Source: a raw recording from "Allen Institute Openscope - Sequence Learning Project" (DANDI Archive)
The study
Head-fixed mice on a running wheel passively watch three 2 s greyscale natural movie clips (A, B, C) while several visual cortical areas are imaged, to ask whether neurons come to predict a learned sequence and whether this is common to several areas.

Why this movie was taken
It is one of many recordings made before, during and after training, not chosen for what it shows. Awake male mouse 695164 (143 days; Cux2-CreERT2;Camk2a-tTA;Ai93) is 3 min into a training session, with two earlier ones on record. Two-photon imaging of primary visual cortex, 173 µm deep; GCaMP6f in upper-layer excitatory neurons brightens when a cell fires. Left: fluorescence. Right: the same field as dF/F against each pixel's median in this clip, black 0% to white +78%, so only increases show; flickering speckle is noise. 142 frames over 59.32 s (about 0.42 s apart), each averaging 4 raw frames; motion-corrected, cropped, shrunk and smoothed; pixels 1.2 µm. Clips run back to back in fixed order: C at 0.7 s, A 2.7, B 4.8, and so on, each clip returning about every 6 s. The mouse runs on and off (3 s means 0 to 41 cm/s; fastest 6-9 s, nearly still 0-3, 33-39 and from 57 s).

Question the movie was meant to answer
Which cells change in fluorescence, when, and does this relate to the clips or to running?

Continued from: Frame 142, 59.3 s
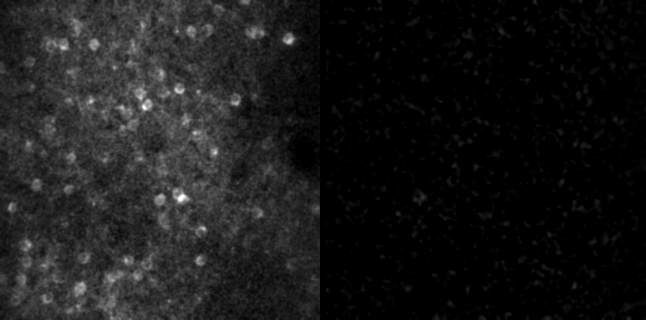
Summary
Layer 2/3 excitatory neurons of V1 integrate visual, recurrent and arousal-related input. Their spikes admit calcium, which GCaMP6f reports over several hundred milliseconds. Throughout this minute they fired sparsely: a few cells burst briefly while most stayed near their medians, but several of the same cells returned at the same moment of a clip. One neuron fired at the end of B (6.7, 12.6, 24.8, 30.7, 48.8, 54.7 s), another about 1 s into B (5.9, 17.7, 29.9, 48.0, 53.9 s), another late in C (8.4, 20.2, 26.5, 50.5, 56.4 s). The second half of A was nearly silent in most cycles. The most intense bursts (42.1-45.9, 49.6, 53.4-54.7 s) filled existing dendrites with calcium, probably through back-propagating spikes. Activity was lowest when the mouse was nearly still.

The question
The movie answers much of it. Clip timing matters: the three neurons above keep to their phases far better than responses shuffled within each cycle would (p<0.001 each), and they are silent in A. The late-B neuron responded in 7 of 10 B clips, with one stray burst in C at 44.2 s. A soma beside the vessel fired early in 4 of 10 C clips (7.6, 25.7, 43.8, 49.6 s), always after C began. Counting the 20 most active cells, about 1.1 were active per frame in B, 0.7 in C and 0.2 in A. Running matters less clearly. The still periods held little firing, and none of these four neurons responded clearly in those at 0-3 and 33-39 s, but speed did not predict activity while the mouse moved, silence came during fast running (8.0 s), and one neuron burst in stillness (36.2 s). One minute with few still periods cannot separate running from arousal.

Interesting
1. A neuron that fires just before C could look like a prediction of C. A recording of the same field a day later, with clips in random order, argues against that: the same soma fired at the end of all nine B clips examined, whether A, B, C or grey followed. I am fairly confident that it follows the content of B. Whether training changed its response needs recordings from before training.

2. Dendritic calcium fades before somatic calcium (42.1-42.9, 44.2-44.6, 53.4-53.9 s). Faster clearance in thin processes is likely; I am fairly sure of the order, less of the cause, since saturation and noise contribute. Faster, unsaturated imaging could test it.

3. A spray of dendrites with no sharp soma lit up 0.4-0.8 s into C at 7.2, 25.2 and 43.3 s, in much the same pattern. It is probably one early-C neuron lying just outside the plane. I am fairly sure of the repeat, less of the single owner; a volume scan could trace the branches to their soma.

